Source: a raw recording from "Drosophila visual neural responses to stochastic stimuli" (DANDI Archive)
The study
The authors alter ion channel expression in single cell types of the fruit fly motion-detection circuit and ask how the timing of excitatory and inhibitory inputs relates to the speed tuning of the direction-selective T4 (light edges) and T5 (dark edges) cells. T4 is excited by Mi1 and Tm3 and inhibited by Mi4 and CT1.

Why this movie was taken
It is one of many recordings, from manipulated flies and genetic controls, and was not chosen for what it shows. This living female overexpresses the potassium channel slowpoke in Mi1; T4 and T5 carry GCaMP6f (brighter when calcium rises). Two-photon imaging of the optic lobe, 930 nm. Left: fluorescence, fixed contrast. Right: dF/F against each pixel's 25th percentile in this clip, -34.9% (black) to +350.1% (white), dim pixels damped. The clip covers 0 to 59.69 s, the first 780 of 12762 raw frames, 4 averaged per frame (about 0.31 s; assumes 13 Hz, although the series header says 3 Hz). Visual stimuli were used, but what was shown and when is not stored. Frames appear already motion-corrected, so black margins and jumps may occur; horizontal stripes or uniform flicker are probably stray stimulus light. Bleaching uncorrected. Scale not recorded; orientation uncertain.

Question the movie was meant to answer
Does calcium in T4 and T5 neurons change during the session in a fly with altered Mi1, and if so where and when?

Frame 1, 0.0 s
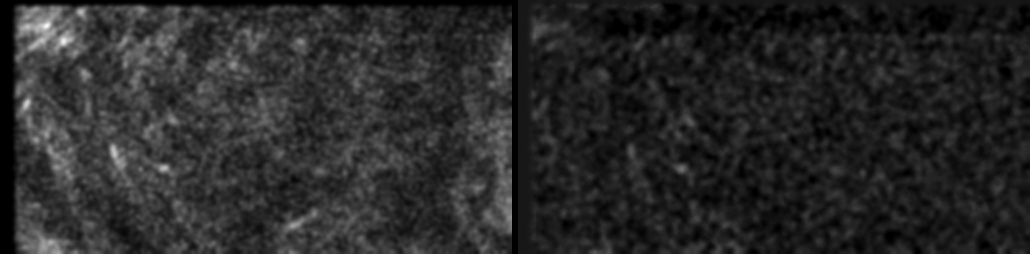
T4 and T5 neurons are near rest here, with no coordinated calcium response. GCaMP6f fluorescence is dim and grainy across the neuropil. It is stronger in one corner and along a few thin, streak-like structures, probably neurites or bundles of them, though brightness alone mixes indicator level, packing and calcium. Relative to each pixel's own low baseline the tissue is almost flat, and only a few small spots among the neurites stand slightly above it, which could be weak local calcium or noise.

From other work, T4 dendrites in the medulla compare inputs from neighbouring points of the eye: Mi1 and Tm3 excite, while Mi4 and CT1 inhibit, and their relative timing helps set preferred direction and speed. T5 does the same for dark edges in the lobula, using other inputs. Both send axons to the lobula plate, where four layers each represent one direction. I cannot assign these compartments confidently here.

Slowpoke is a calcium- and voltage-gated potassium channel. Extra slowpoke in Mi1 probably changes how quickly Mi1 repolarises, and so the timing of T4 excitation. T5 should be less directly affected. Without stimulus times or a control, this clip can show when and where calcium rises, but not the manipulation's effect.

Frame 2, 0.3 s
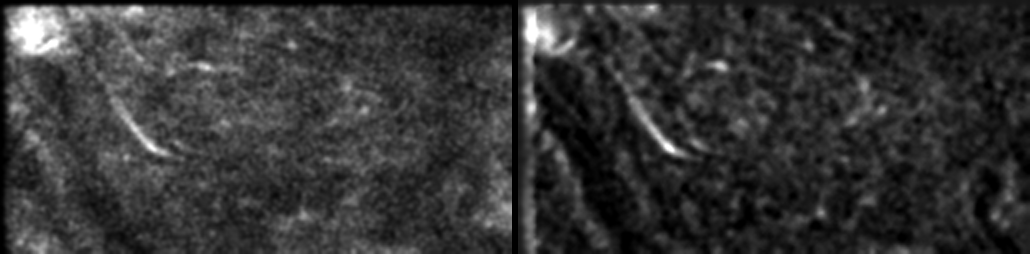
The fly's brain most likely moved relative to the imaging plane here, so a calcium response in T4 or T5 cannot be read cleanly. A long, thin neurite that was not visible 0.3 s ago now runs unbroken through the neuropil and curves at its end, while the tissue beside it falls below its baseline. The labelled tissue has slipped sideways, and landmarks on the far side match their usual pattern poorly, so depth has probably changed too. Muscle contraction or a postural movement could be the cause, though neither is visible. The neurite itself may still be active: in this densely labelled tissue a resting fibre is hidden among its neighbours, and a calcium rise would also make it stand out suddenly.

The bright corner neuropil is now far above baseline, with raw signal about 1.7 times that of the previous frame. A calcium rise there is possible, but the movement could contribute, and the bright strip along the edge is a margin effect. Background also lifts weakly in quiet tissue, perhaps from stray stimulus light. Calcium would be the better reading where signal rises or falls while the landmarks stay in place.

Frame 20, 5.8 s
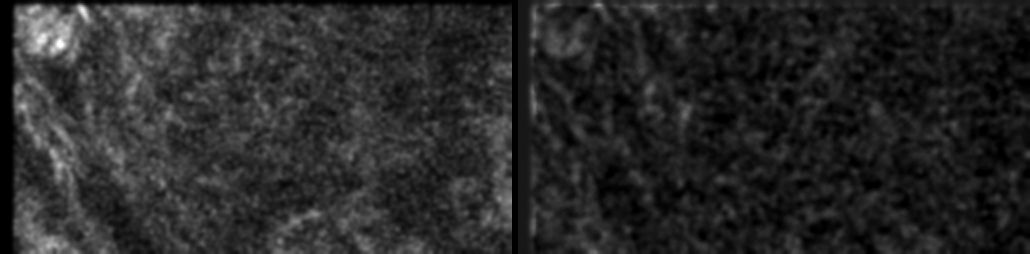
The brain settles back after the movement, and T4 and T5 return to near baseline with no travelling calcium response. The long curved neurite fades within about a second and the sideways displacement is over by about 2.5 s. The corner neuropil behaves differently. Its streaked pattern stays nearly the same from about 2 s, alternating between sharper streaks and a rounder outline, yet its signal keeps sinking, by roughly a fifth between 2 and 5.8 s. Movement therefore helps explain the first second or two, but the later decline occurs in place. A slow fall in calcium after a rise at the start of the recording is plausible. Early bleaching of this brightest region would look similar.

The corner still shines strongly in raw fluorescence at 5.8 s although its dF/F is low, so much of that brightness is probably dense, indicator-filled processes rather than ongoing activity. The oblique fibres beside it are now clear, again near baseline. This steadier view is a better reference for judging later calcium rises.

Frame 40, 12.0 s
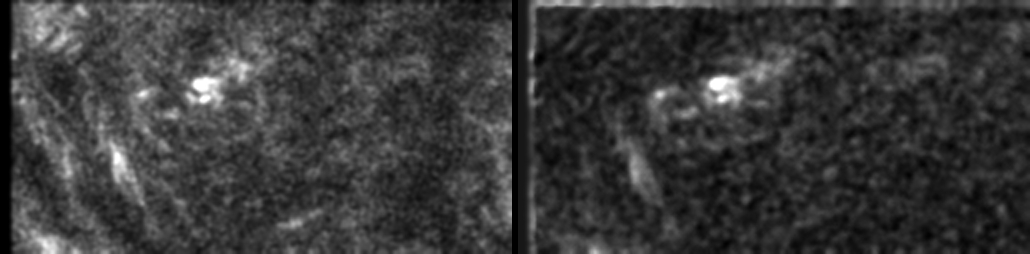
T4 or T5 cells now respond in sequence across the neuropil, most likely to an edge moving through the fly's visual field. Calcium is near baseline until about 10.5 s. At 10.8 s a patch rises at the edge of the field farthest from the corner neuropil, around a short process there. A kinked neurite and a spot follow at 11.1 s, a pair of fibres with a diffuse patch at 11.4 s, and a thick fibre segment with a cluster of rounded spots at 11.7 s. By 12.0 s a brighter cluster, several-fold above its own baseline, lies nearer the corner side.

The corner and oblique fibres stay recognisable and the tissue barely shifts, so displacement does not explain an ordered march of this length. Optic-lobe neuropils are retinotopic (PMC5582866), so a passing edge should recruit neighbouring columns one after another. The spots are probably terminals or dendritic swellings, and the fibres their neurites.

Background in quiet tissue climbs from about 8.6 s, equally in dim and bright places, as stray light from a brightening screen would. That points to a bright edge and so to T4, although the stimulus record is missing. Control flies without altered Mi1 show fronts at the same clock time.

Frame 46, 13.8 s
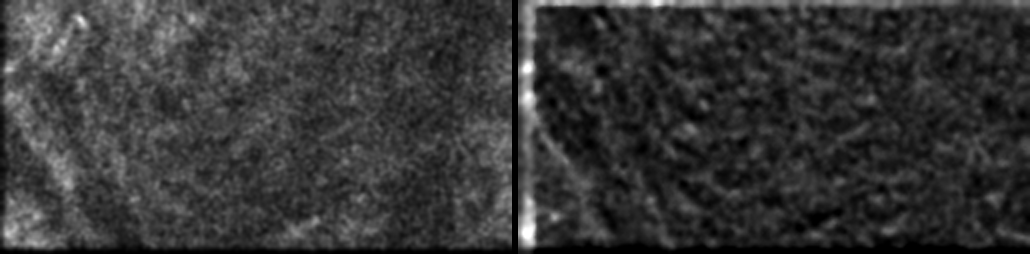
The calcium response in T4 or T5 cells completes its passage and dies away. At 12.3 s a larger, brighter cluster lies nearer the corner-side edge, reaches that edge by 12.6 s and is almost gone by 12.9 s. A smaller spot beside it shifts the same way and ends as a short streak at 13.2 s, while bright segments pass to the outer oblique fibres. The front therefore crosses the field in about 1.8 s. Each site stays bright for only one or two frames, as expected if each column is driven briefly while the edge crosses its receptive field.

Meanwhile the corner streaks, oblique fibres and a short distant process keep roughly their positions, which supports sequential recruitment rather than one structure sliding through the plane. Background remains at its raised level after the cells fall silent, so the screen probably stays bright. T4 cells prefer moving bright edges (PMC7069908), making them the likelier source.

A brain movement does come afterwards: at 13.8 s the margin shifts and fibres show paired light and dark edges, but no labelled process brightens with it.

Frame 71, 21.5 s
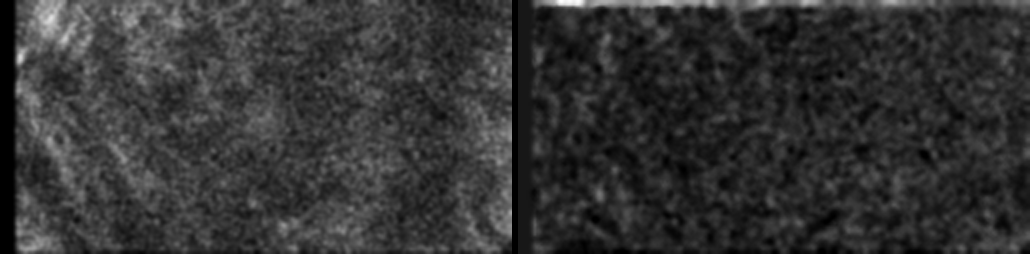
T4 and T5 stay close to their resting calcium level for most of this interval, and no branch or layer shows a sustained or travelling response. From about 15 to 19 s the oblique fibres, the corner neuropil and a short, bright process near the opposite edge of the neuropil all remain recognisable, yet their dF/F is almost flat. Their raw brightness therefore probably reflects dense, indicator-filled processes. The uniform background keeps the higher level it reached near 12 s. If that is stray light, the screen is now bright and still, and silence is what motion detectors should show: T4 and T5 respond to moving edges, not to steady light.

At 20.3 s weak light and dark patches appear together, and the short process blurs. By 21.5 s it is faint and its place lies below baseline, while the patches have mostly subsided. A small shift in position or depth explains this mixture better than calcium. It also shows what movement alone does here: mixed, weak changes in many places at once, with no bright arbors and no order across the neuropil.

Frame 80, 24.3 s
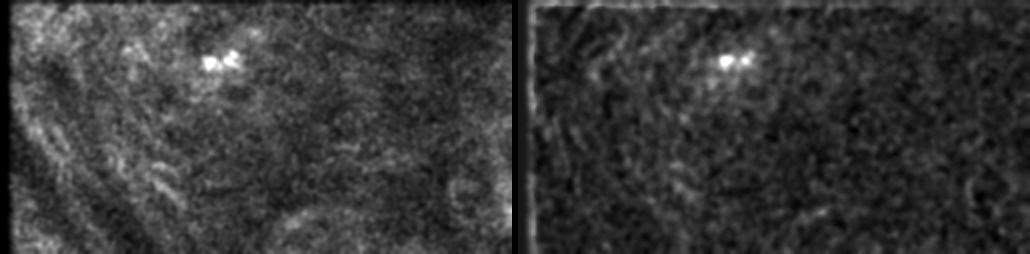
T4 or T5 cells carry a second travelling calcium response, most likely to another moving edge. The neuropil stays near baseline until about 22.8 s. At 23.1 s outer oblique fibres and a faint patch near the edge farthest from the corner rise together. By 23.4 s a short process and rounded patches lie at the inner side of the fibres, at 24.0 s a diffuse patch is raised nearer the corner side, and by 24.3 s two compact spots, closer still to that edge, stand several-fold above baseline while the diffuse patch subsides.

The front runs in the same direction as the one roughly 12 s earlier, as neighbouring retinotopic columns would if an edge moved the same way. The tissue also shifts slightly and a ring-like outline sharpens elsewhere, but this displacement is far smaller than the distance the activity travels, and the main landmarks stay recognisable.

Uniform background starts to fall from about 22 s, just before the cells respond. A dark edge replacing the bright screen would do this, and would favour T5 over T4. The softer, more diffuse patches may reflect a different cell set, but polarity remains inferred.

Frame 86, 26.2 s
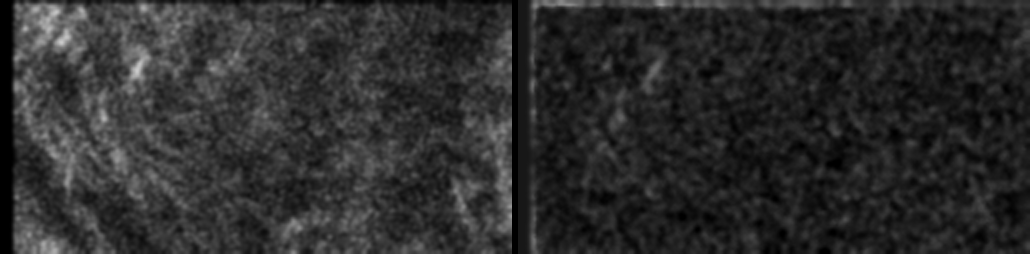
The travelling response leaves the field, and T4 or T5 processes return to near baseline with one short process fading last. The two compact spots give way within 0.3 s to a diffuse patch against the corner-side edge, gone by 24.9 s, which continues the earlier order of recruitment. A short process and fibres beside the corner then brighten.

The short process rises from 24.6 s to a peak at 25.2 s and falls by about half in the next frame, leaving a weak tail in place at 26.2 s. A quick fall followed by a tail is plausible for calcium being cleared from one branch and the indicator unbinding. It is probably a neurite or terminal of cells just driven by the front. The process changes shape somewhat and the distant ring-like outline opens into a slanted streak by 25.8 s, so a small change of depth contributes, but the displaced tissue is back in register by 25.2 s.

Background now drops toward the lower level seen before 9 s. That fits a dark edge having crossed the screen, and T5 as the probable main responder.

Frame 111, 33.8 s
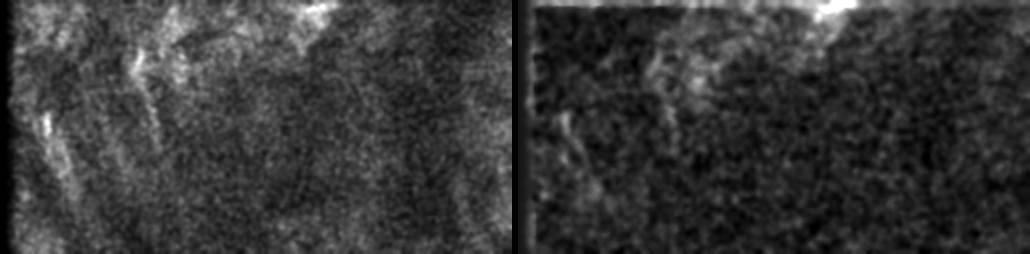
T4 and T5 stay close to resting calcium until about 32.9 s, and then a third response starts, this time from the corner-side edge. The short process beside the oblique fibres keeps a weak signal until about 27.7 s and is gone by 28.0 s; no front crosses the neuropil during the quiet. Background meanwhile settles at its low level, as a dark, still screen would give.

At 33.2 s a small curved process lights up at the corner-side edge. By 33.5 s a chain of bright spots runs along that edge and down the fibres, and by 33.8 s a long neurite, a diffuse patch and a compact region at the edge are all raised. The tissue has hardly shifted at these moments, so the new neurites most likely stand out because calcium has risen in them, not because they have entered the plane.

The two earlier fronts ended at this edge, whereas this one begins there, so the stimulus has probably reversed direction. Background is climbing again from about 32.6 s, which suggests a bright edge and T4. Different fibres may light up partly because opposite directions drive different T4 subtypes, which project to different lobula plate layers.

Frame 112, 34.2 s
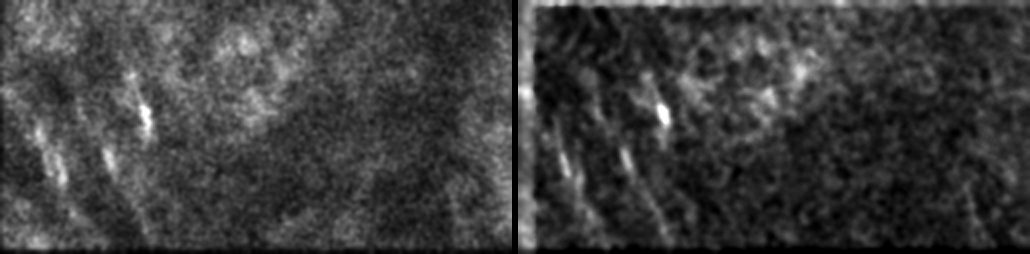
The calcium front moves inward from the corner-side edge, recruiting the next T4 or T5 cells, while the brain also slips a little. Within 0.3 s the compact region at the edge goes dark and a patch of bright spots surrounding small dark gaps rises deeper in the neuropil. Beside it, several roughly parallel oblique fibres carry short bright segments well above baseline, probably neurites of the cells now being driven.

The dark gaps could be unlabelled profiles, or simply less active columns, among active branches. The loss at the edge and the gain farther in are one step of the same ordered advance, as expected when an edge leaves one receptive field and enters its neighbours.

The tissue is genuinely displaced here by a few per cent of the neuropil's depth along the front, and the margin shifts. That accounts for the paired light and dark edges on some fibres and for part of the redrawn texture. It is sideways to the front, however, and too small to carry activity from the edge to the middle of the field. Movement and a stimulus-driven response therefore occur together.

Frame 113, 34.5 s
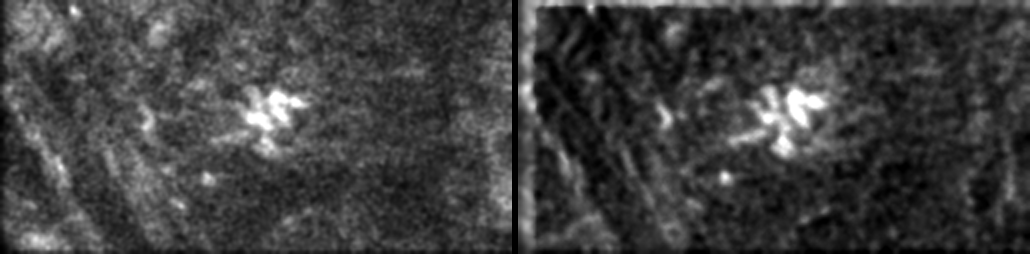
One or a few T4 or T5 cells now show a compact, branched arbor, most likely because the moving front has reached them and their calcium is high. Within 0.3 s, thick lobes joined by thinner necks stand out beyond the former gapped patch, and a thin neurite extends from one side. This shape suggests a terminal or dendritic tuft with swellings, but I cannot tell which.

The lobes exceed their own baseline several-fold and are the brightest structures in raw fluorescence. The arbor lies farther from the corner-side edge than the patch active 0.3 s ago, continuing the same line of advance, and the patch dims as the arbor brightens. A column that fires as its neighbour falls silent is what a moving edge should produce. Only a few cells reaching a strong response would explain why single arbors can be picked out.

The brain is still displaced sideways and the fibres are partly redrawn, so focus may sharpen the arbor's outline. Outside the active zone most of the tissue stays near baseline: the response is local at any instant, though it sweeps through much of the population.

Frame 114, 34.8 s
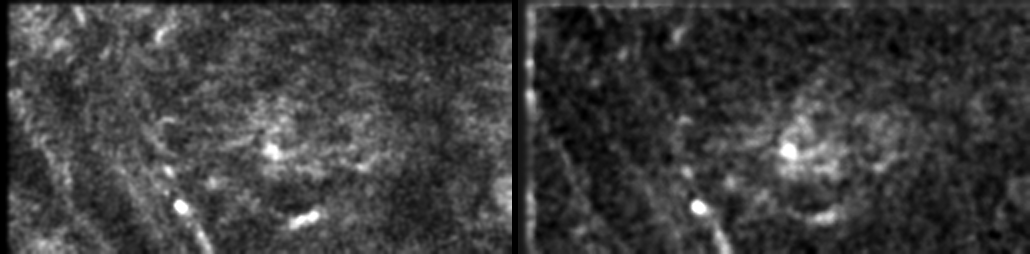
The calcium front has passed the branched arbor and now drives T4 or T5 processes farther from the corner. Within 0.3 s its upper lobes and side neurite fade, leaving one compact spot near the lowest lobe amid a fainter, lacy patch. The trailing lobes go dark first and the leading one stays bright, which fits a response travelling through the array. Their fast loss means that calcium and indicator signal both fall quickly once the edge has gone by, although the brain is also sliding back toward its usual position.

Elsewhere, a round swelling and a short length of neurite stand well above baseline along the oblique fibres, probably the axons or connecting neurites of cells active in this part of the map. A short, notched process ahead of the patch, near the edge opposite the corner, is starting to rise. It is very bright in raw fluorescence but only moderately raised in dF/F, so it holds much indicator even at rest. These sites lie apart from one another yet change together in step with the front, as different compartments of the same retinotopic columns would.

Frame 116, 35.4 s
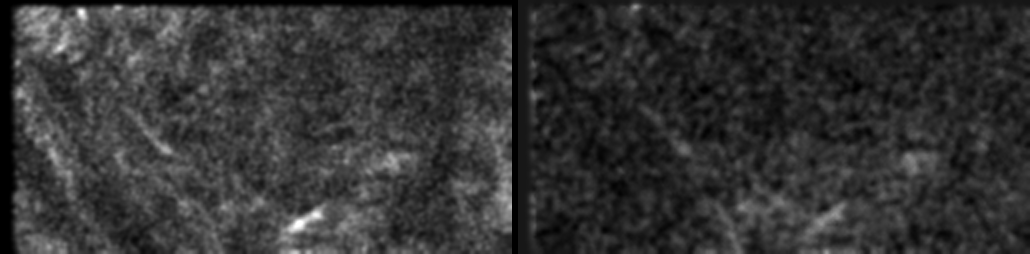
The calcium front reaches the edge farthest from the corner, and T4 and T5 then return close to baseline. At 35.1 s the compact spot, the round swelling and most of the lacy patch are gone, a smooth, curved neurite is bright along the oblique fibres, and the notched process flares several-fold above baseline with weaker spots on either side. This process lies at the place where the first response, near 11 s, began, so the same retinotopic strip has now been crossed in the opposite order, in about 2 s.

By 35.4 s the process is a thinner, tilted streak, still bright in raw fluorescence but only slightly raised in dF/F. It is recognisable in the quiet periods too, so it is a densely labelled structure that stays in view and briefly brightened. The curved neurite shrinks at the same time. The tissue is back in register by now, which makes falling calcium the better explanation for this last fade.

Background remains above its level before the sweep. A bright edge moving the opposite way, with T4 as the probable responder, fits both observations.

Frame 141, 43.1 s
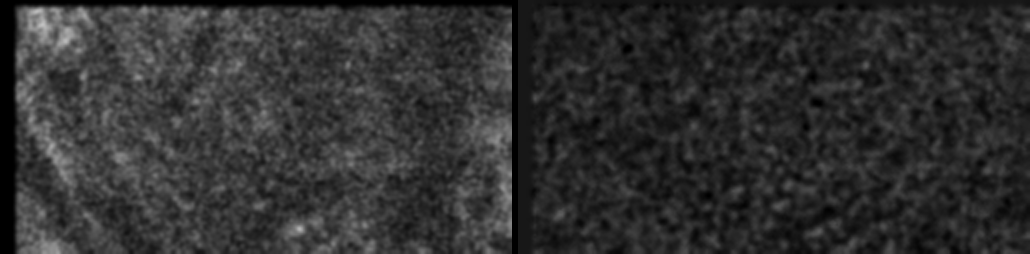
T4 and T5 return to resting calcium and stay there for the whole interval, with no local or travelling response. By 35.7 s the raised fibres and patches are gone, and dF/F then stays almost within its grain. The corner neuropil, the outer oblique fibres and, more faintly, the short process near the edge opposite the corner keep reappearing in raw fluorescence. This supports the view that indicator-filled processes normally occupy these sites, and that the brain has settled in its usual plane.

Small movements continue: the margin shifts at 39.4 s, a ring-like outline comes and goes on the far side, and the short process varies between a streak and a spot. None of this lights up an arbor, so such movement is not enough to produce responses like those near 12, 24 and 34 s.

Uniform background holds the same raised level as at 14-22 s. The screen has probably been left bright and still, so these motion detectors have nothing to report. The quiet cannot be attributed to slowpoke in Mi1, because the same cells responded strongly a few seconds ago.

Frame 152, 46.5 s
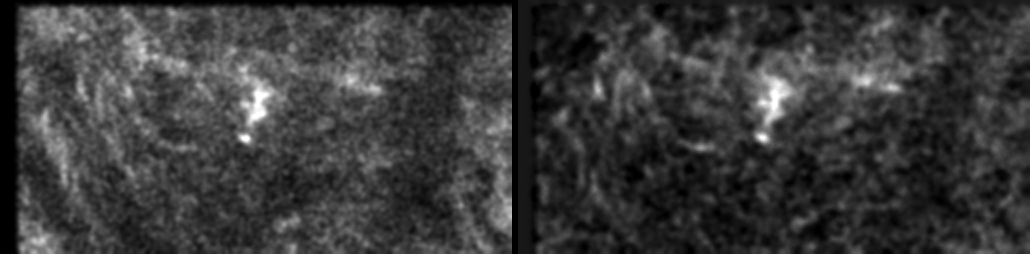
One short T4 or T5 process carries a brief local calcium rise, and about 2 s later a fourth travelling response begins. Beside the corner neuropil, the process starts to rise at 43.4 s, holds about threefold its baseline from 43.7 to 44.3 s, loses more than half of the increase by 44.6 s and is nearly gone at 44.9 s. The corner and fibres stay recognisable and the surrounding dF/F is flat, so this is convincing activity in place. It belongs to no front, and may be spontaneous or driven by another part of the visual field. Its fall shows that signal here can drop substantially in 0.3 s without movement.

At 45.5 s a curved process lights up at the corner-side edge. A branching neurite and spots follow at 45.8 s, spots deeper in at 46.2 s, and a lobed arbor with a separate compact spot below it at 46.5 s. This is the direction and nearly the same path as near 34 s, about 12 s later. Movement accompanies it only at 46.5 s, after the front has started. Responses at 12 s intervals with a shared reversal point strongly to a repeated moving stimulus.

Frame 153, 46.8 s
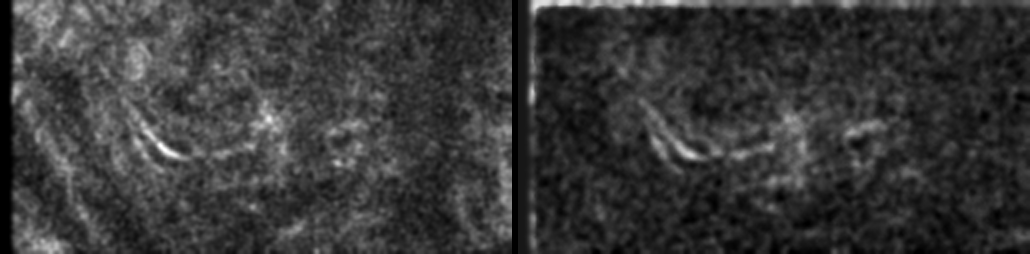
The calcium front moves on from the lobed arbor to T4 or T5 processes farther from the corner. Within 0.3 s the lobes and the compact spot below give way to a faint, patchy tuft, and a long, smooth neurite, with a thinner fibre alongside, curves from the oblique fibres toward it. A short arc lay near its bend at 46.5 s, so the same neurite was probably beginning to rise then. It may supply the tuft, which would make this one cell seen from fibre to arbor, but continuity is not certain.

Farther along, a broken ring surrounds a dark centre, perhaps active branches around an unlabelled profile. Tuft, ring and neurite bend form a band at roughly one distance from the corner-side edge, as columns viewing the same strip of the visual field would.

The margin shifts as the tissue recovers from a small displacement, which may sharpen some outlines. An arbor followed by a smooth curved neurite also appeared between 34.5 and 35.1 s. A second sweep in the same direction through the same map explains this order directly.

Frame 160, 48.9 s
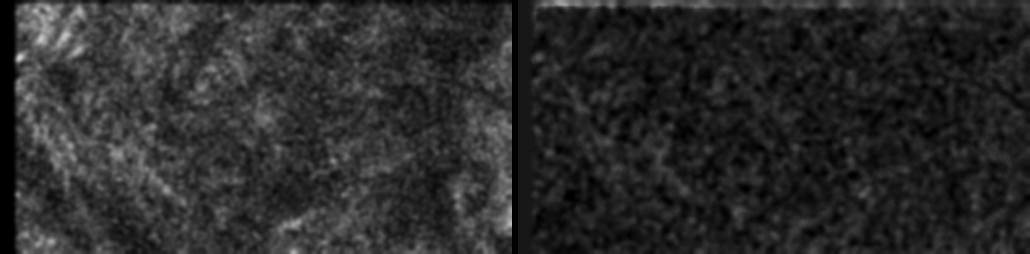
The fourth front reaches the far side of the neuropil, and T4 and T5 then return to near baseline. The curved neurite, tuft and broken ring fade within 0.3 s. At 47.1 s activity lies in patches near the edge opposite the corner and in a bright swelling on the oblique fibres. The swelling stays at nearly the same site at 47.4 s, and by 47.7 s the outer fibres carry the strongest signal. All are weak at 48.0 s and close to baseline by 48.3 s. The fibres are probably neurites of the driven columns, still emptying of calcium after the front has left the field.

A short process beside the corner neuropil also brightens at 47.1 s, deeper than the one active near 44 s and probably a different branch.

Background falls over the same period to its low level by about 49 s. A dark edge moving in the same direction as the bright edge of the 34 s sweep would account for this, with T5 as the probable responder.

By 48.9 s the corner, though still streaked, and the oblique fibres are recognisable with almost flat dF/F, so no response outlasts the sweep.

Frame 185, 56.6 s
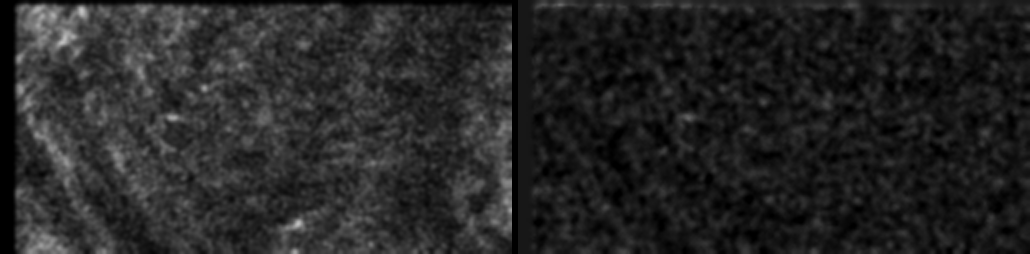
T4 and T5 stay close to resting calcium for nearly eight seconds, with no travelling or sustained response. The corner neuropil, the oblique fibres, the short process near the edge opposite the corner and the ring-like outline on the far side remain recognisable in raw fluorescence, while dF/F barely leaves its grain. Background holds its low level, as with a dark, still screen.

The one clear local event is a small spot just inside the oblique fibres. It rises from about 54.8 s, peaks at 55.1 s at more than twice its baseline, and lingers more weakly at nearly the same site to 56.6 s, with a dip at 56.3 s. The tissue hardly moves during the rise, so a calcium increase in one swelling or branch is likely. Like the short process near 44 s, it belongs to no front and could be spontaneous. The fibres look smoother and more separated by 56.6 s, so slight changes of depth may account for the flicker in its tail.

Responses have come about every 12 s, so the next would be due in about two seconds.

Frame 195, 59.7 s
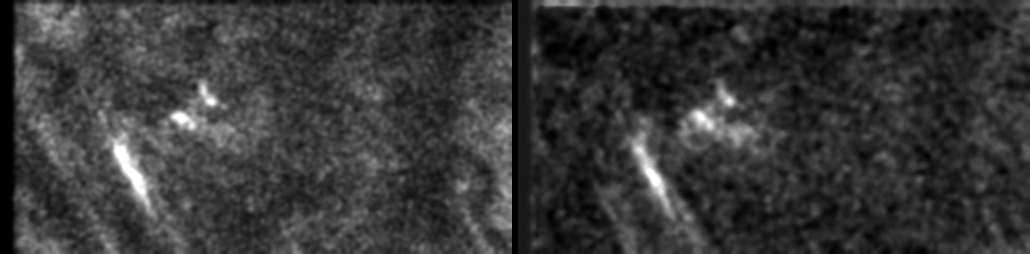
A fifth travelling response begins as the clip ends, and it repeats the first one in the same T4 or T5 cells. The small spot is gone by 57.2 s and the neuropil stays near baseline until about 58.5 s. Weak patches rise around the short process at the edge opposite the corner at 58.8 s. A thin, kinked neurite follows at 59.1 s, a pair of fibres at 59.4 s, and a thick, straight segment with a lobed cluster, both several-fold above baseline, at 59.7 s.

These are the structures and the order seen at 10.8, 11.1, 11.4 and 11.7 s, now 48.0 s later. The same neurites lighting up frame for frame is hard to obtain from repeated brain movement, and the tissue shifts little here. It is the expected result of the same edge crossing the same receptive fields again. The segment and cluster are brighter this time, so response size varies between repeats.

Background climbs from about 57 s, again suggesting a bright edge and T4. A visual response is therefore very likely. An effect of slowpoke in Mi1 still cannot be judged from this fly alone.

